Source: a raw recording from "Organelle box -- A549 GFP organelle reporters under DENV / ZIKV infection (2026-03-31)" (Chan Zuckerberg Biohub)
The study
Live A549 human lung adenocarcinoma cells, each well carrying one of six GFP organelle markers, were imaged in 3D every 6 hours on a spinning-disk confocal, uninfected (two wells) or infected with Dengue or Zika virus.

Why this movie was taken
It is one of nine fields of Zika well D5 filmed with this marker; Dengue (C5) and uninfected (A5, B5) wells serve for comparison. Nobody chose it for what it shows. Left: GFP-tagged CLTA, a marker for clathrin-coated vesicles, as a maximum projection that may not span the whole cell depth, gamma 0.7, fixed contrast; the brightest parts can saturate. Right: label-free phase, one plane, reconstructed from brightfield. Scale 0.352 µm per pixel; fluorescence is reduced in size. Only 4 frames, at 0, 6, 12 and 18 h after the first; filming began a few hours after virus was added, dose not given. No channel reports which cells are infected. Cells can move, divide or detach unseen between frames. Bleaching, drift and focus are uncorrected. Fields of one well may overlap and are not independent replicates.

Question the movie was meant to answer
Do the distribution and brightness of the CLTA signal, and the cells' shape and number, change over 18 h in a Zika-exposed well, and how does this compare with the other conditions?

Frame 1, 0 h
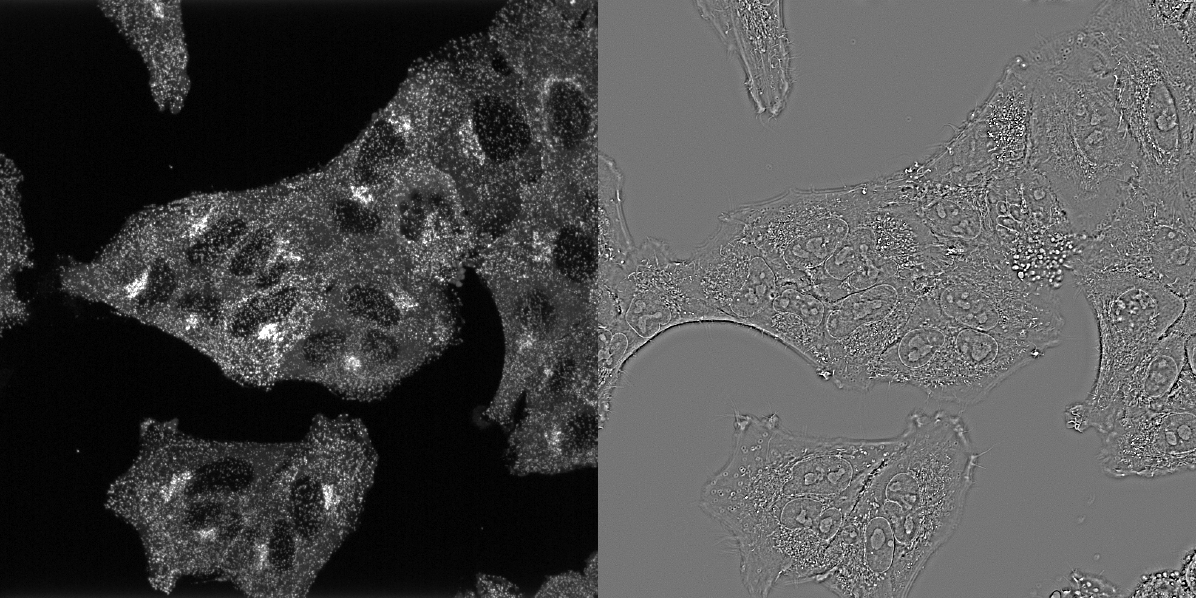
These A549 cells run two clathrin-dependent routes that the CLTA tag reports together. Clathrin light chain A is part of the three-legged triskelia that form coats: at the plasma membrane they bud endocytic vesicles, and at the trans-Golgi network and endosomes they sort cargo. Triskelia then return to a cytosolic pool for reuse.

Both sites appear active now. Fine puncta cover the tagged cells out to their free edges and even over the dark nuclei, where the projection probably catches coats on the membrane above or below. Most also hold a compact, bright cluster beside the nucleus, probably trans-Golgi and nearby endosomes, over a fainter cytosolic haze. Brightness varies between neighbours, and a few cells at the left, seen in phase, carry no detectable tag, so signal partly reflects expression.

Zika is known to enter by clathrin-mediated endocytosis [PMC6500006], replicate on ER membranes and leave through the Golgi. Filming starts hours after virus addition, so it mainly tests later effects on trafficking and survival.

The cells lie flat in cohesive islands with open space between them, and most show one intact nucleus with clear nucleoli. One cell instead has several small nuclear profiles, probably a lobed or fragmented nucleus. Beside it lie crowded refractile granules, and granular cells also sit in the lower corner. The granules are optically dense, as blebs, lipid droplets or dying-cell debris would be; fluid vacuoles are less likely. Nothing here identifies infected cells; this is a starting reference, not a pre-infection baseline.

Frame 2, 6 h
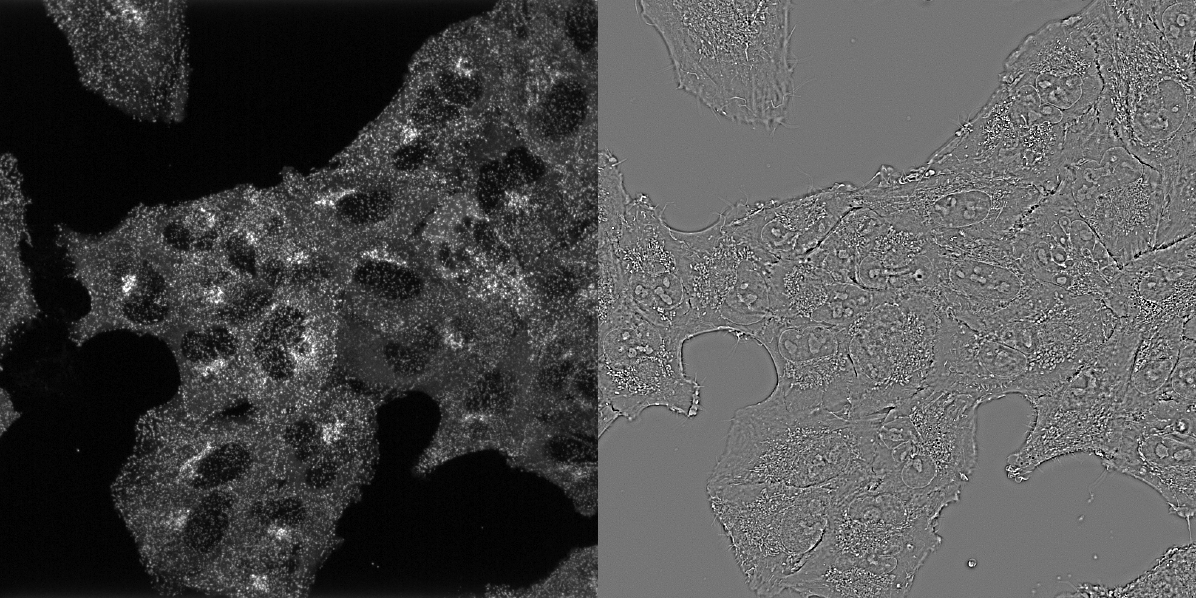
The cells have spread and migrated into much of the open space, joining separate islands into a more continuous sheet. Cells now cover about 74% of the field in phase, up from 63%. The central and lower islands touch, and the cleft toward the neighbouring group has shortened to a small bay. Uninfected fields close at a similar pace, so this is ordinary A549 behaviour. Phase still shows borders between many cells, so this looks like new cell-cell contact rather than cell fusion. Division may have contributed, but none was caught.

Clathrin organisation persists: CLTA puncta still cover cell surfaces and most labelled cells keep a juxtanuclear cluster. The brightest clusters are about a fifth dimmer, but those in uninfected fields also fade, by 11 to 19%. Bleaching or flattening of the cells is therefore a likelier explanation than virus-altered trafficking.

The refractile granules have largely dispersed or gone, so whatever they were did not spread through the sheet. A cell nearby has several rounded voids in its CLTA signal. In phase, at least some match small nuclear outlines holding nucleolus-like bodies, so they are probably lobes or fragments of its nucleus rather than vacuoles. There is no widespread rounding or loss, so no clear cytopathic effect yet.

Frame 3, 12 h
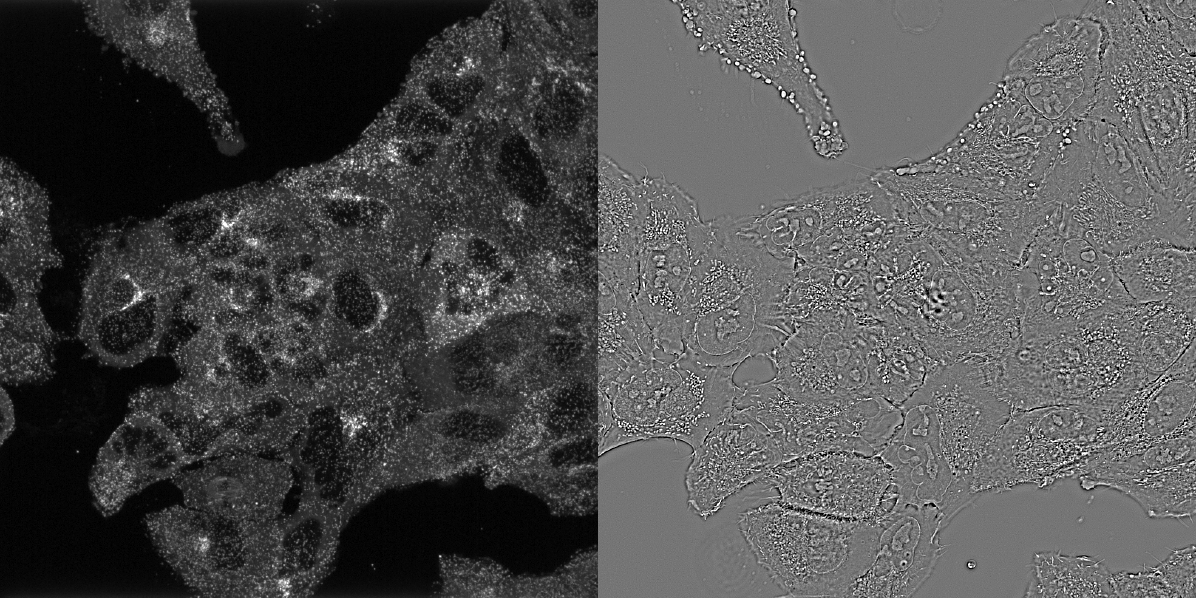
One cell in the lower group is probably in mitosis, and its clathrin has been redeployed. A faint, fibrous, lens-shaped CLTA signal about 13 µm long replaces the dark nucleus and bright juxtanuclear cluster. Phase shows no nuclear outline there, but a short band of dense bars crosses the lens, as chromosomes at a metaphase plate would. In other cells, mitotic clathrin binds the spindle with TACC3 and ch-TOG and helps crosslink its microtubules [PMC4489650], while the Golgi disperses. The cell is still fairly flat but has pulled partly away from its neighbours. It can therefore still enter division, though its infection status is unknown.

Around it, the sheet keeps closing: the left-hand bay has narrowed to a small hole in phase, and the lower notch has filled in. Surface puncta persist. Perinuclear CLTA varies from tight crescents to looser patches, so no uniform trafficking change is evident.

A small group of coarse bodies, darker in phase than the surrounding cytoplasm, has appeared in the central sheet. Dark contrast suits fluid-filled vacuoles, but bodies out of the phase plane could look similar.

The isolated upper cell has narrowed into a tail, and refractile beads line its edge and one sheet margin. These are probably blebs or retraction remnants. Cells in uninfected and Dengue fields bead in the same way, so ordinary motility or stress is enough to explain them. Widespread cell loss is still absent.

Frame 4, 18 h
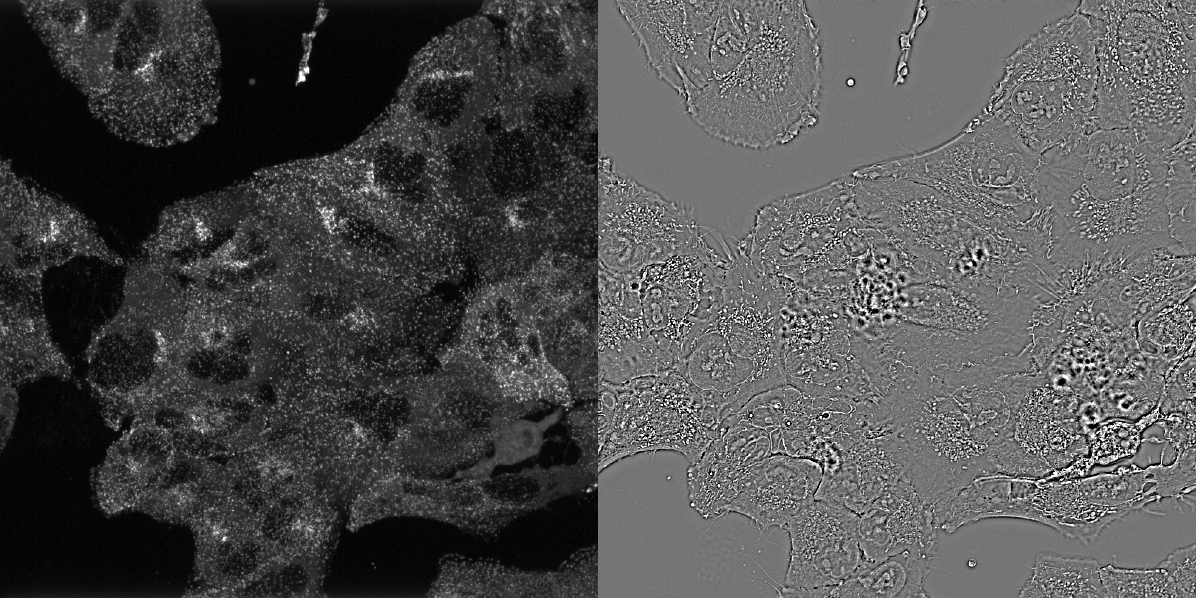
Several cells have now accumulated coarse bodies in the cytoplasm, where at 12 h only one small group was obvious in phase. Most are 1 to 2 µm across, the largest nearly 4 µm, and darker than the cytoplasm around them, as fluid-filled vacuoles would be. In other work, Zika drives ER-derived vacuolation that can end in paraptosis-like death [PMC6971992]; swollen endolysosomes, engulfed debris or out-of-plane material would also fit. The bodies leave no matching holes in the CLTA projection, perhaps because coats above or below fill them in. The bright cell at the right does have CLTA-free gaps, but they mostly lie outside its group of dark bodies and may be parts of a lobed nucleus, like its similar gaps at 12 h.

Beside that cell, another is compact with long, thin processes, and its CLTA is mostly diffuse with few puncta. Coats may have disassembled as it retracts, perhaps while dying, or its thickness may blur them.

Elsewhere surface puncta and perinuclear clusters persist, so coat assembly has not failed generally. Where the upper cell had narrowed, a broad, largely bead-free edge now advances. It may have respread, but two nuclei and two clusters are in view there, so a neighbour or daughter could have moved in. A bright fragment nearby may be shed cell material. The mitotic figure is gone, but its daughters cannot be traced.

Cell stress is patchy. Another field of this well gains similar bodies by 18 h and a third does not; the two uninfected fields and one Dengue field examined show almost none at that time. That makes a Zika effect plausible, not shown.

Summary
A549 cells use clathrin at two main sites: plasma-membrane coats for endocytosis and trans-Golgi/endosomal coats for sorting, both drawing on a shared cytosolic pool. At 0 h, CLTA labels surface puncta and bright juxtanuclear clusters in cohesive islands. The cells then spread and join, covering 63% of the field at 0 h and 84% at 18 h, as uninfected cells also do. By 12 h one lower cell carries a faint, lens-shaped signal crossed by a plate-like band in phase, so it is probably in mitosis with clathrin on its spindle. The isolated upper cell is narrowed and beaded at 12 h; a broad edge occupies its place at 18 h. By 18 h several cells contain coarse bodies, dark in phase, and one compact, probably retracting cell has mostly diffuse CLTA. Most labelled cells keep puncta and clusters, so coat assembly continues through the time filmed. Infection probably began before filming, but no channel shows which cells carry virus.

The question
Partly. CLTA distribution stays broadly the same from 0 to 18 h. Mean CLTA brightness within labelled cells falls about 26%, but it also falls 11 and 20% in one field from each uninfected well, 16% in a Dengue field, and 15 and 18% in two other Zika fields. Puncta density declines 12 to 20% everywhere. Dimming is thus not specific to Zika; bleaching and flattening are likely causes. The brightest clusters fade 36 to 39% in the Zika and Dengue fields against 22 and 28% in the uninfected ones, a hint too small to trust with so few wells. Spreading and edge beading also occur without virus. The clearest difference is the coarse bodies: abundant at 18 h in two of three Zika fields, nearly absent then in the two uninfected fields and one Dengue field. No widespread loss occurs; cell number was not measured reliably. With one Zika well, none of this can be attributed to infection. Testing that needs per-cell measurements with viral antigen across independent wells.

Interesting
1. Coarse bodies, dark in phase, become common between 12 and 18 h in this field and one other field of the well. Their contrast and timing suit virus-linked vacuolation, known for Zika in other work [PMC6971992], but they leave no holes in the CLTA projection and could lie outside its depth. Moderate confidence in the change, low in the cause. Test: image every few minutes with ER, LAMP1 and lipid-droplet markers, then stain for viral antigen, in several wells per condition.

2. A bright cell with several CLTA-free gaps sits in the right-centre region in every frame. From 0 to 12 h phase shows small nuclear outlines with nucleolus-like bodies in this cell, some matching gaps, so it is probably one cell with a lobed or fragmented nucleus, a state present from the first frame. Low to moderate confidence, because identity across 6 h gaps is uncertain. Test: add a DNA and a nuclear-envelope marker.

3. The compact cell at 18 h has a diffuse CLTA signal but few puncta, suggesting coat loss during retraction or death. The appearance is clear, but the cause is not; thickness or out-of-focus haze could mask puncta, and an uninfected field holds a compact, tethered cell too. Test: take full-depth stacks with AP2, transferrin uptake, and caspase and membrane-integrity dyes in infected and uninfected wells.

